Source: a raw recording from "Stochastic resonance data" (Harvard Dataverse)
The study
The authors patch-clamp single cells isolated from the rabbit sinoatrial node (the heart's pacemaker), inject sine-wave or noise currents of different amplitudes in current clamp, and image calcium, to examine the role of stochastic resonance (noise helping a system respond to weak signals).

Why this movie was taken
It is one of forty calcium recordings, collected to compare cells without and with noise current; some may be repeat trials on one cell. Perforated patch; no drug listed. No current is injected at 0-10 s (frames 1-250, the cell's own baseline); 25 pA white-noise current is injected through the pipette at 10-20 s (frames 251-500). Noise timing and camera rate are inferred from voltage traces, which are not shown. Left: calcium indicator fluorescence (dye not recorded), grey, fixed contrast. Right: same field as smoothed dF/F, black 0 to white 0.98, relative values only; movement or focus shifts also show here. 500 frames, 40 ms each, whole 20 s; each averages 16 camera frames, binned 2x2, so faster events are blurred. Pixel size unknown. Other cells or debris may be in view; nothing is labelled. Straight horizontal steps or fine grids are probably camera artefacts. Brightness is not comparable between movies.

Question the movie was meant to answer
Does the cell's calcium activity differ between the period without current and the period with noise current, and if so how, when and where?

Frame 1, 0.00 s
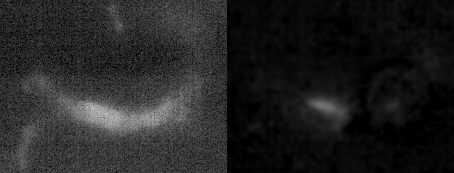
A single pacemaker cell from the rabbit sinoatrial node lies as a long, curved spindle with tapering arms, held by a perforated patch that preserves much of its internal signalling. In such cells, as known from other work, two coupled oscillators set the beat. Sarcoplasmic reticulum, loaded by SERCA, releases calcium through ryanodine receptors as local events; sodium-calcium exchange turns that calcium into inward current, which joins HCN and calcium-channel currents to depolarise the membrane. An action potential then opens L-type channels and triggers release throughout the cell. Cells whose clocks couple weakly may show only local releases without beating. The experiment asks whether 25 pA of noise, starting at 10 s, changes this calcium activity, for instance by helping subthreshold depolarisations reach threshold.

At present the cell receives no injected current and is not in a whole-cell transient: dF/F is raised mainly in one elongated patch of the thick cell body, while most of the rest stays near baseline. This is probably a spontaneous local release or part of a wave, though a single frame cannot show whether it is spreading or fading. The faint ring around the opposite arm does not follow the cell's outline and may reflect movement or focus rather than calcium.

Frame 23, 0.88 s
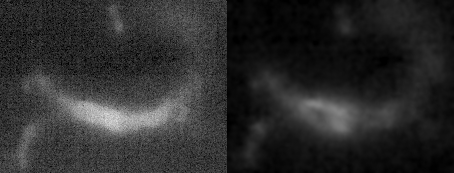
The cell beats on its own without injected current, and its calcium clock appears to run ahead of each beat. The patch at 0.00 s was pre-beat release, because calcium fills the whole cell over the next 80 ms and is gone by 0.32 s. The cycle then repeats: the thick body releases from 0.40 s and more strongly at 0.44 s, while the arms stay near baseline. Calcium rises almost together along the whole cell by 0.48 s, too synchronously for a slow wave, so an action potential probably opened L-type channels throughout. It falls back within about 0.25 s, as expected if SERCA refills the stores and sodium-calcium exchange extrudes the rest. After a brief quiet phase, the same body region releases again at 0.84 s. By 0.88 s the signal is stronger there and faintly raised in the arms, probably catching the third upstroke, about 0.43 s after the last.

The body fades before the arms during the first two beats, perhaps because its stores had already partly emptied. The short outlying segments flash in step, so they may be branches of this cell or coupled neighbours.

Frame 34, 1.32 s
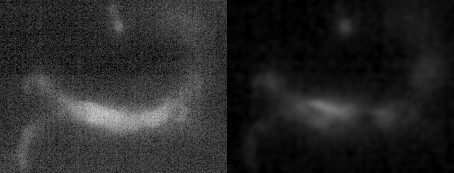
The cell completes its third spontaneous beat and then re-enters its local-release phase, so its baseline rhythm without current is repeating at about 0.43-0.44 s per cycle. The release seen in the body at 0.88 s precedes a whole-cell transient by 0.92-0.96 s, which has largely cleared by 1.12 s as calcium is removed from the cytosol. The cell then stays quiet through 1.24 s, probably while SERCA refills the stores and ryanodine receptors recover. Small, scattered body sites release at 1.28 s and strengthen by 1.32 s.

At the peak, the body region that released early rises less than its flanks and arms. This supports partial store depletion or receptor refractoriness there, although a higher resting signal would also reduce dF/F.

At 1.32 s the strongest release is in the body, but both arms and the outlying segments are also raised, most clearly as spots in the hooked arm, the long arm and one segment. Several sites may therefore contribute inward sodium-calcium exchange current before the beat, although such a widespread rise more probably means that its upstroke has just begun. At the peak, the other segment's signal joins the nearer arm, favouring a branch of this cell.

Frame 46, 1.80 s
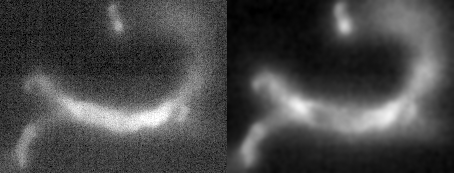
The cell fires its fourth and fifth spontaneous beats, and a smaller visible release precedes the fifth. Calcium is high throughout the cell by 1.40 s, mostly cleared by 1.56 s and at baseline at 1.64 s. At 1.72 s only a faint, confined patch of the body has begun releasing; by 1.76 s one body streak is still the strongest site, but both arms are already faintly raised, and the whole cell is lit by 1.80 s. The beats remain about 0.44 s apart. The extent of visible release therefore does not alone set beat timing; membrane currents such as HCN and calcium-channel current probably carry much of the final depolarisation.

The early-releasing body again rises less than its flanks, but the contrast is weaker at 1.80 s. Less prior store depletion could explain this, as could sampling a different phase of the transient.

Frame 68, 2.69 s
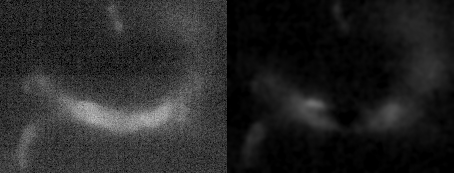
The cell fires its sixth spontaneous beat and then starts releasing calcium again, so its baseline rhythm holds at roughly 0.44-0.48 s. Calcium is high throughout by 2.24 s, peaks near 2.28 s and is mostly cleared by 2.40 s. The cell is near baseline from 2.48 s, probably while SERCA refills the stores and ryanodine receptors recover, until a very faint spot flickers in the body at 2.57-2.61 s.

Release is weak at two separate body sites at 2.65 s and strengthens by 2.69 s, while the mid-body between them stays dark. Because the faint first spot lay between these sites, nearer the one toward the hooked arm, release may have spread outward from it; independent firing of separate ryanodine receptor clusters remains possible. The arms and outlying segments are also faintly raised, so an upstroke is probably just starting.

The mid-body rises less at the 2.28 s peak and also lags now, although most of the dark gap did not visibly release beforehand. Prior depletion may therefore not be the whole explanation; fewer release sites, slower calcium entry into a nucleus there, or higher resting fluorescence could contribute.

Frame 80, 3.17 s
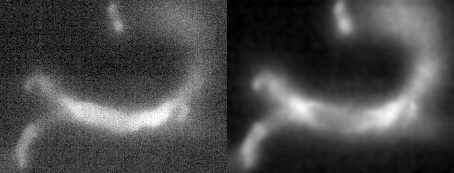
The cell fires its seventh and eighth spontaneous beats about 0.45 s apart, so its rhythm without current remains steady. The release at 2.69 s leads into a whole-cell transient by 2.73 s. Calcium is falling by 2.85 s, nearly cleared by 2.93 s and at baseline at 3.01 s. At 3.05 s one small site in the body releases, by 3.09 s activity has moved to a neighbouring site closer to the mid-body, and by 3.13 s it occupies the flanks while the arms begin to rise; the whole cell is lit by 3.17 s. Release therefore probably spreads from one ryanodine receptor cluster to the next, as described in these cells (PMC11592670), although separate clusters could have fired in turn. The initiating sites vary between cycles, probably because the receptors open stochastically as stores refill.

The mid-body again peaks below its flanks but holds the faint residue at 2.93 s, so early fading there is not a feature of every beat. A small rise with slow clearance fits a nucleus, but the residue is too faint to settle it.

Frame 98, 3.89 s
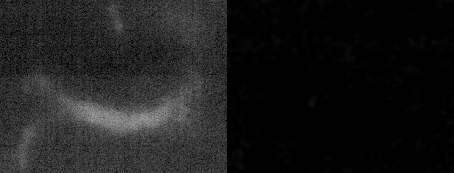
The cell completes its ninth spontaneous beat, about 0.46 s after the last, and is back in the quiet phase, so its rhythm without current holds. Calcium is at baseline by 3.45 s. The body begins releasing at 3.53 s, and by 3.57 s it releases strongly between its mid-point and the flank nearer the hooked arm, while the arms stay near baseline. One frame later the whole cell is lit, again too synchronously for a wave; calcium is high at 3.69 s, mostly cleared by 3.77 s and near baseline by 3.85 s, probably through SERCA and sodium-calcium exchange. No clear release has resumed by 3.89 s.

The part of the body that released early is dimmest at 3.69 s and stays dim as calcium falls. The dip is deeper than at 3.17 s, after a weaker visible release, which revives store depletion or receptor refractoriness as an explanation, though the two frames may sample different phases. Without slow residue there, the nucleus explanation loses support.

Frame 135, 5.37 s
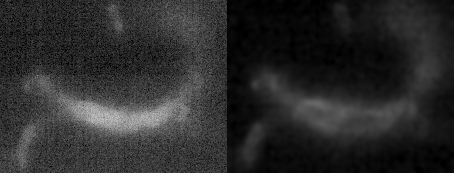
The cell fires three more spontaneous beats, at about 4.04, 4.47 and 4.94 s, and starts another near 5.37 s. The intervals of 0.43-0.47 s show that its baseline rhythm holds. In the last full cycle, calcium is already rising everywhere at 4.93 s after a compact body release at 4.89 s, peaks by 4.97 s, is mostly cleared by 5.13 s and stays at baseline through 5.25 s. At 5.33 s only the mid-body shows clear release, a small one, yet by 5.37 s the body, arms and outlying segments are all raised, so an action potential has probably just begun.

The body flank nearer the hooked arm leads at 4.93 s, then is overtaken at the peak and is dimmest at 5.05 s. High resting fluorescence alone cannot explain that reversal, which favours early release followed by depletion or refractoriness.

At 5.37 s this flank's margins exceed its interior. Sinoatrial cells largely lack T-tubules, so calcium may begin rising beneath the membrane, though a slowly filling nucleus could look similar.

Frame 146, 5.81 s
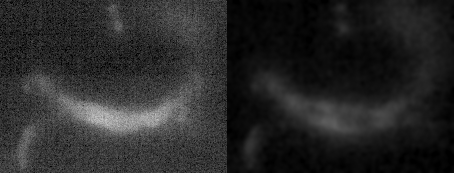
The cell completes the beat that began at 5.37 s and starts another about 0.44 s later, so its rhythm without injected current still holds. Calcium is high throughout by 5.45 s, well into decline by 5.53 s, almost cleared by 5.61 s and at baseline at 5.65 s, as expected from SERCA and sodium-calcium exchange. At 5.73 s the cell shows one clear release, a small patch in the body toward the hooked arm. By 5.81 s the whole body and, more weakly, the arms and outlying segments are raised, so an action potential is probably just beginning.

The mid-body, the site of release at 5.33 s, rises least at 5.45 s and stays dim at 5.53 s, while the flank next to the hooked arm is bright. Because the dip again roughly matches the preceding release site, local store depletion or receptor refractoriness gains support. The lack of clear mid-body residue at 5.61 s argues weakly against a slowly filling nucleus.

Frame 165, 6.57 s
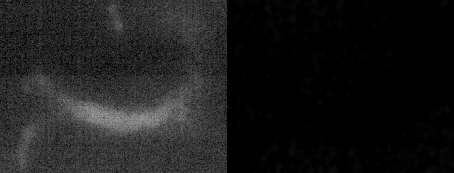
The cell completes another spontaneous beat and returns to its quiet phase. Its rhythm without current still holds, since this upstroke at about 6.25 s follows the one near 5.81 s by 0.44 s. The cell is at baseline at 6.13 s and still essentially silent at 6.17 s. By 6.21 s an elongated streak of the body and mid-body is releasing clearly while the arms remain dark, and one frame later calcium is raised from the body to both arms and the outlying segments. The local release thus starts late but still precedes the beat, so it could add inward sodium-calcium exchange current to the membrane currents during the final depolarisation. Calcium peaks near 6.29 s, is mostly cleared by 6.41 s and is at baseline by 6.53 s.

The part of the body on the side of the hooked arm that releases at 6.21 s leads at 6.25 s but is the dimmest part at 6.29 and 6.33 s. Brief early release could locally deplete stores or leave ryanodine receptors refractory, although earlier removal of calcium there could look similar.

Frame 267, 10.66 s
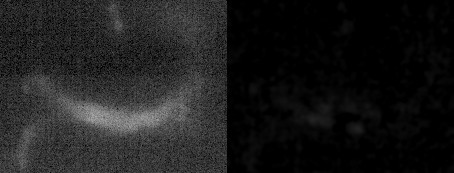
The cell keeps beating with the noise current now on: about 0.6 s into the noise, this cycle looks like those without current. It fired eight beats between the one at 6.25 s and noise onset, at intervals of 0.42-0.48 s, and none was missed. The noise begins as the beat of about 9.80 s is ending. The mid-body then releases faintly at 10.18 s and strongly at 10.22 s while the arms stay near baseline, and one frame later the whole cell is lit, 0.45 s after the last upstroke. Calcium is still high at 10.34 s, falling by 10.38 s, mostly cleared by 10.42 s and at baseline from 10.50 to 10.62 s. At 10.66 s two weak, separate patches of the mid-body resume release, about 0.4 s after the upstroke, as in baseline cycles.

This cell reached threshold in every baseline cycle, so noise has no failed beats to rescue; shifts in beat timing would be its likelier effect, and one cycle cannot show that. Its transients had already become slightly smaller over the 10 s before the noise, so a smaller transient later would not by itself point to the current.

The region that released at 10.22 s is dimmest at 10.34 s, again fitting local store depletion or receptor refractoriness.

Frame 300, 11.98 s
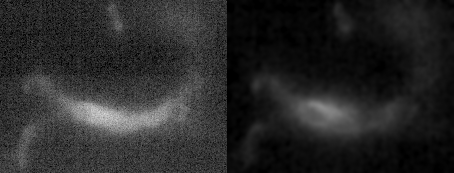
The cell keeps its baseline rhythm nearly 2 s into the noise. After beats near 10.71 and 11.14 s, upstrokes begin at 11.54 and 11.98 s, with intervals of 0.43-0.45 s. The body starts releasing at 11.50 s; calcium rises faintly along the body and arms at 11.54 s, fills the whole cell by 11.58 s, is nearly cleared by 11.78 s and is at baseline at 11.82–11.86 s. The noise therefore has no clear effect on these cycles, perhaps because the cell's own pacemaker currents already carry it reliably to threshold.

The next cycle shows release recruiting quickly. A thin arc in the body toward the hooked arm releases at 11.94 s, and by 11.98 s that site is the brightest streak in a strongly raised body, while the arms have only begun to rise. Ryanodine receptors there probably fired before or early in the action potential.

The mid-body and its neighbour toward the hooked arm are dimmest at 11.66 s although the visible release at 11.50–11.54 s was weak, so depletion may not fully explain the dip; fewer release sites or faster local removal could contribute.

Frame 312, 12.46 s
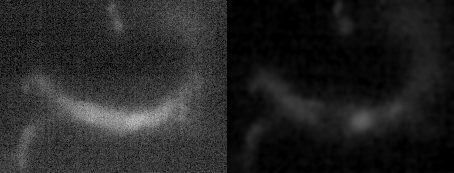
The cell completes the beat that began at 11.98 s and starts another about 0.48 s later. That only just exceeds the longest interval before the noise, so one cycle is not evidence that noise shifted the timing. Calcium is high throughout by 12.06 s, well into decline by 12.14 s, almost cleared by 12.22 s and at baseline at 12.30 s, so removal by SERCA and sodium-calcium exchange looks as fast as before the noise.

The body region that released early at 11.98 s is dimmest at 12.06 s, while the flank toward the long curved arm is brightest, again fitting local depletion or refractoriness.

The mid-body releases faintly at 12.38 s. By 12.42 s that release has widened across the mid-body, with a second patch toward the hooked arm, and at 12.46 s the mid-body is dimmer while a compact site farther toward the curved arm stands out over a weak rise along both arms and the outlying segments. The release probably travelled along the body from one ryanodine receptor cluster to the next, leaving the first sites refractory or depleted, although separate clusters could have fired in turn.

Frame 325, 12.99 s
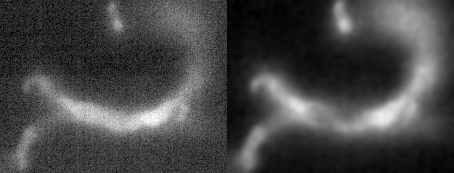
The cell completes the beat begun at 12.46 s and fires again, with its arms still dark at 12.91 s and the whole cell lit by 12.99 s. This cycle lasts about 0.48 s, the second in a row slightly longer than the 0.44 s average without current. The noise could be delaying threshold, but small differences of this kind also fit beat-to-beat variation or slow drift. Clearance is unchanged: calcium peaks near 12.55 s, is well down by 12.63 s and is at baseline by 12.75–12.83 s.

At 12.91 s the mid-body releases as two patches near its opposite margins, and by 12.95 s the brightest site has moved toward the flank next to the curved arm. The first patches probably lie close to the membrane, where sodium-calcium exchange could turn their calcium into inward current, although the smoothed image cannot fix their depth.

The mid-body is dimmest at both 12.55 and 12.99 s. It had released before each of these beats, so local depletion or refractoriness fits both, although fewer release sites there could add to it.

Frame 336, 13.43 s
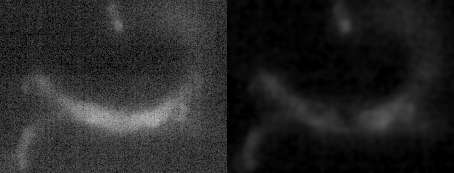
The cell clears its last beat and begins another, with a weak rise along the body, both arms and the outlying segments by 13.43 s. Removal still looks as fast as before the noise: calcium is falling at 13.07 s, mostly cleared by 13.15 s and at baseline at 13.23–13.27 s.

The last three cycles, from 11.98 s, each last about 0.48 s, against an average of 0.44 s without current and a longest baseline cycle of just under 0.48 s. The seven cycles since 10.26 s average about 0.46 s, because the first four were at the old pace. The cell may therefore be slowing, or noise could be adding small shifts; three cycles cannot decide.

The body releases early this time, by 13.31 s with the arms dark. The activity reaches the mid-body at 13.35 s and stretches weakly along the body at 13.39 s; at 13.43 s the mid-body is dim while the flank toward the curved arm leads. A similar order occurred at 12.38–12.46 s. Release probably spreads toward that flank and leaves the earlier sites refractory or depleted. In this cycle it runs for more than 0.1 s before the upstroke, so it does not trigger the beat at once.

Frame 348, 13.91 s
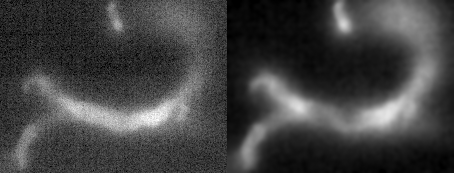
The cell completes the beat begun at 13.43 s and fires again between 13.83 and 13.91 s, a cycle of about 0.44 s. This single return to the baseline interval shows that the preceding longer cycles were not a fixed slowing, though it cannot exclude beat-to-beat variation widened by the noise. Removal by SERCA and sodium-calcium exchange also looks unchanged: calcium is high at 13.51 s, well down by 13.59 s, almost cleared by 13.67 s and at baseline at 13.75 s.

Release starts as one patch of the body at 13.79 s. At 13.83 s the body between its middle and the hooked arm releases as two streaks with a weaker neighbouring patch, while the arms stay dark; several ryanodine receptor clusters probably fire together. That region is dimmer than both flanks at 13.91 s, fitting depletion or refractoriness. A similar dip at 13.51 s also followed release in that part of the body, so it fits the same explanation, although a fixed difference stays possible. The flank toward the curved arm led at 13.43 s, yet the opposite flank is brightest by 13.51 s, so an early lead does not mean a larger transient.

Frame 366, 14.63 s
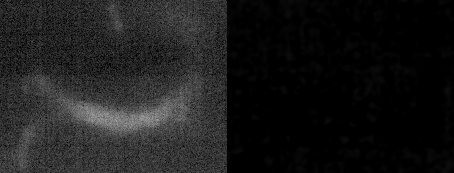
The cell completes another beat with the noise on and returns to its quiet phase. Its upstroke between 14.31 and 14.35 s follows the last by about 0.45 s, close to the average without current. Removal by SERCA and sodium-calcium exchange also looks unchanged: calcium is falling by 14.43 s, nearly cleared by 14.51 s and at baseline at 14.59–14.63 s.

The pre-beat release shows its order clearly this time. The mid-body releases first, as one small patch at 14.23 s, and by 14.27 s that patch has shifted slightly toward the curved arm. By 14.31 s the starting spot is dark while both neighbouring parts of the body are active, with only a faint rise in the hooked arm and outlying segments. Release probably spread both ways and left the centre refractory or depleted, although separate clusters could have fired in turn. The paired sites at 2.69 s looked alike and also followed a faint spot between them.

The mid-body is still dimmer at 14.35 s but nearly matches its neighbours by 14.47 s, which favours a temporary local state over a purely fixed difference.

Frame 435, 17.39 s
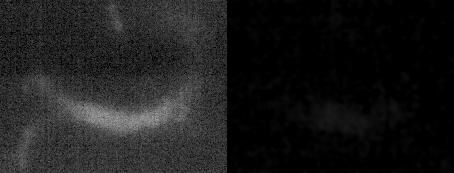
The cell still beats and clears calcium normally about 7 s into the noise, but its rhythm has become less even. It fired near 14.80, 15.24, 15.73, 16.20, 16.68 and 17.12 s, without a missed beat. These six cycles average about 0.46 s and range from 0.44 to 0.50 s, against 0.44 s without current. Noise, slow drift or ordinary variation could produce this.

The cell is silent at 16.95–16.99 s and releases only faintly at 17.07 s, in the body toward the hooked arm and, unusually, at a separate spot in the long curved arm. One frame later the whole cell is raised, so membrane currents probably drive much of this upstroke. Other cycles release earlier: at 16.55 s a compact mid-body spot precedes the upstroke by about 0.12 s. The arm spot at 17.07 s may be local release or the action potential's first calcium entry.

Calcium peaks near 17.15 s with the mid-body only moderately below its flanks, and is mostly gone by 17.27 s. A trace fading in the mid-body at 17.35–17.39 s looks like residue, not new release. Slow clearance there fits a nucleus or a thicker part of the cell, and after so little early release the mid-body also had more calcium to clear.

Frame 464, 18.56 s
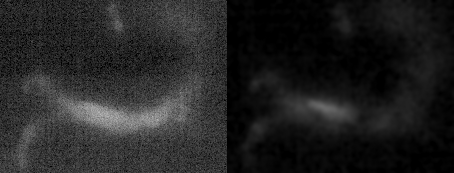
The cell clears one more whole-cell transient with the noise on and, by 18.56 s, is probably starting the next action potential. Calcium is raised throughout at 18.12 s, peaks near 18.16 s, is mostly cleared by 18.28 s and is at baseline from 18.36 to 18.44 s, so removal by SERCA and sodium-calcium exchange still looks unchanged.

The beats near 17.65 and 18.11 s end cycles of about 0.52 and 0.47 s, and the current one is about 0.46 s. The 0.52 s cycle is longer than any without current, although the body had released by 17.56 s, nearly 0.1 s before its upstroke. Visible release therefore does not trigger a beat at once; the membrane must still reach threshold. The cell is slightly slower and less regular late in the noise, which variation, drift or noise could explain.

Faint, separate body sites appear at 18.52 s; one frame later a strong streak spans the gap between them while the arms rise only weakly. These clusters probably recruited neighbouring ryanodine receptors.

The streak lies largely where calcium was lowest at 18.16 s. A shortage of release sites therefore explains the dip poorly; temporary depletion or refractoriness fits better, especially as the same part of the body had released strongly at 18.08 s.

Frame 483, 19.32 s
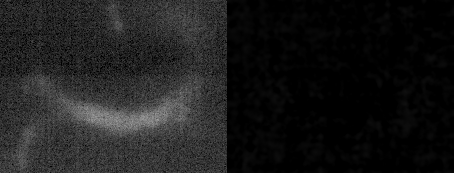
The cell completes another beat with the noise on and returns to its quiet phase. A weak streak of release near the mid-body at 19.00 s resembles the 18.56 s site, so the same ryanodine receptor clusters probably fired again. Calcium rises across the body and faintly in the arms at 19.04 s, fills the whole cell by 19.08 s and is almost cleared by 19.28 s, so SERCA and sodium-calcium exchange seem to work at their usual pace.

This cycle is about 0.49 s, and the four since 17.11 s average about 0.49 s. The late slowing from 0.44 s is therefore more secure than single cycles suggested. It was absent in the first 2 s of noise and grew during it, which fits a slow noise effect, drift or calcium-clock rundown. The rhythm itself did not drift in the 10 s before the noise, so a steady drift from the start is unlikely.

The mid-body dims early at 19.16 s, where release had occurred, again fitting depletion or refractoriness. After the 18.60 s beat it instead kept clear residue at 18.80–18.88 s, gone by 18.92 s, which does not recur at 19.28 s. A nucleus could slow clearance there, but residue in only some beats suggests that the amount the mid-body releases during the beat also matters.

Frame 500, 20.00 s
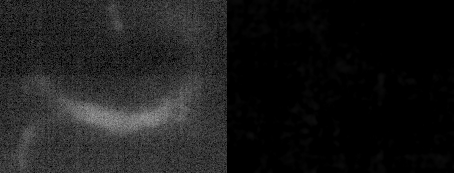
The cell completes its last beat in the noise and ends the recording in its quiet phase, with its rhythm still uneven and slightly slow. The mid-body releases strongly by 19.56 s, over a weak rise in the hooked arm and an outlying segment, and the upstroke follows about 0.53 s after the last, the longest cycle in the recording. The whole cell is lit by 19.60 s, mostly cleared by 19.80 s and near baseline by 19.84 s, so removal by SERCA and sodium-calcium exchange shows no obvious change. At 20.00 s, about 0.40 s after the upstroke, no release is visible, whereas most cycles without current had resumed local release by then, though not yet fired.

The mid-body again releases early and then peaks below its flanks. Its faint patch at 19.88 s sharpens at 19.92 s and is gone by 19.96 s. Because it grows again after the general decay, it is probably a small release, about 0.3 s after the upstroke, that failed to recruit neighbours.

Noise rescued no missed beats, because there were none, and did not clearly change the strength of release or its lead before the beat. The late lengthening could be a slow effect of noise, drift or calcium-clock rundown; without a recovery period, this recording cannot separate them.

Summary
This sinoatrial cell beat by itself throughout the movie. In such cells, local ryanodine-receptor release and membrane pacemaker currents are known to drive each action potential together. Here, most cycles began with local release in the body while the arms stayed dark (0.84, 3.57, 6.21, 10.22, 13.83 s), on average about 0.07 s before the upstroke. In several cycles release moved or spread between neighbouring sites (3.05–3.13, 12.38–12.46, 14.23–14.31 s), as known from rabbit cells (PMC11592670). A nearly simultaneous whole-cell rise followed, too synchronous for a slow wave, so an action potential probably opened L-type channels throughout. Calcium then fell within about 0.25 s, probably through SERCA and sodium-calcium exchange, and a quiet phase followed.

The cell fired 23 transients before the noise and 21 during it, with none missed. Cycles averaged 0.444 s at baseline (s.d. 0.016 s), with no trend, and 0.44 s in the first 2 s of noise. From about 12 s they averaged 0.47 s (s.d. 0.026 s) and reached 0.53 s at the end.

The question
Partly answered. The cell fired regularly without current, so noise had no failed beats to rescue; by contrast, two other cells of this study given 25 pA (recordings 612 and 617) fired whole-cell transients only during the noise. Release strength, its lead before the beat, whole-cell spread and clearance were alike in both periods. Calcium activity did differ modestly in timing: the cycle lengthened by about 7% and became more variable, starting about 2 s after noise onset rather than at once. Transients also became smaller, but this decline had already begun in the baseline period together with falling resting fluorescence, so it fits bleaching, dye loss or rundown better than a noise effect. The absence of a trend in rhythm before the noise argues against steady drift, but one trial without a recovery period or time-matched control cannot separate noise from later rundown.

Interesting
First, the mid-body often releases early and then peaks below its flanks (3.57–3.69, 6.21–6.33, 10.22–10.34, 13.83–13.91 s). Across the movie, the stronger the early release, the deeper the dip tended to be. Local store depletion or receptor refractoriness is therefore the likelier cause, although differences in sampled phase could contribute. After beats with little early release the mid-body instead clears late (17.35, 18.84 s), so a nucleus or thicker cytoplasm may add to it. Faster confocal imaging with a store-calcium indicator and a nuclear stain would test this.

Second, visible pre-beat release varies several-fold in strength, from faint at 1.72 and 18.52 s to strong at 3.57 s, without predicting the interval. Membrane currents may compensate for weak release. In other rabbit cells the timing of release does predict cycle length (PMC3695077); here, too, longer cycles tended to have later first release, although that delay is part of the cycle itself. Simultaneous voltage and calcium imaging, with ivabradine or low-dose ryanodine, would help.

Third, outlying segments flash in step with the cell, half-rising within a few milliseconds of the long arm on average. They may be its own branches or electrically coupled neighbours. The synchrony is clear, but the connection is uncertain. A membrane stain with z-stacks, dye filling through a ruptured patch, or gap-junction block would distinguish them.

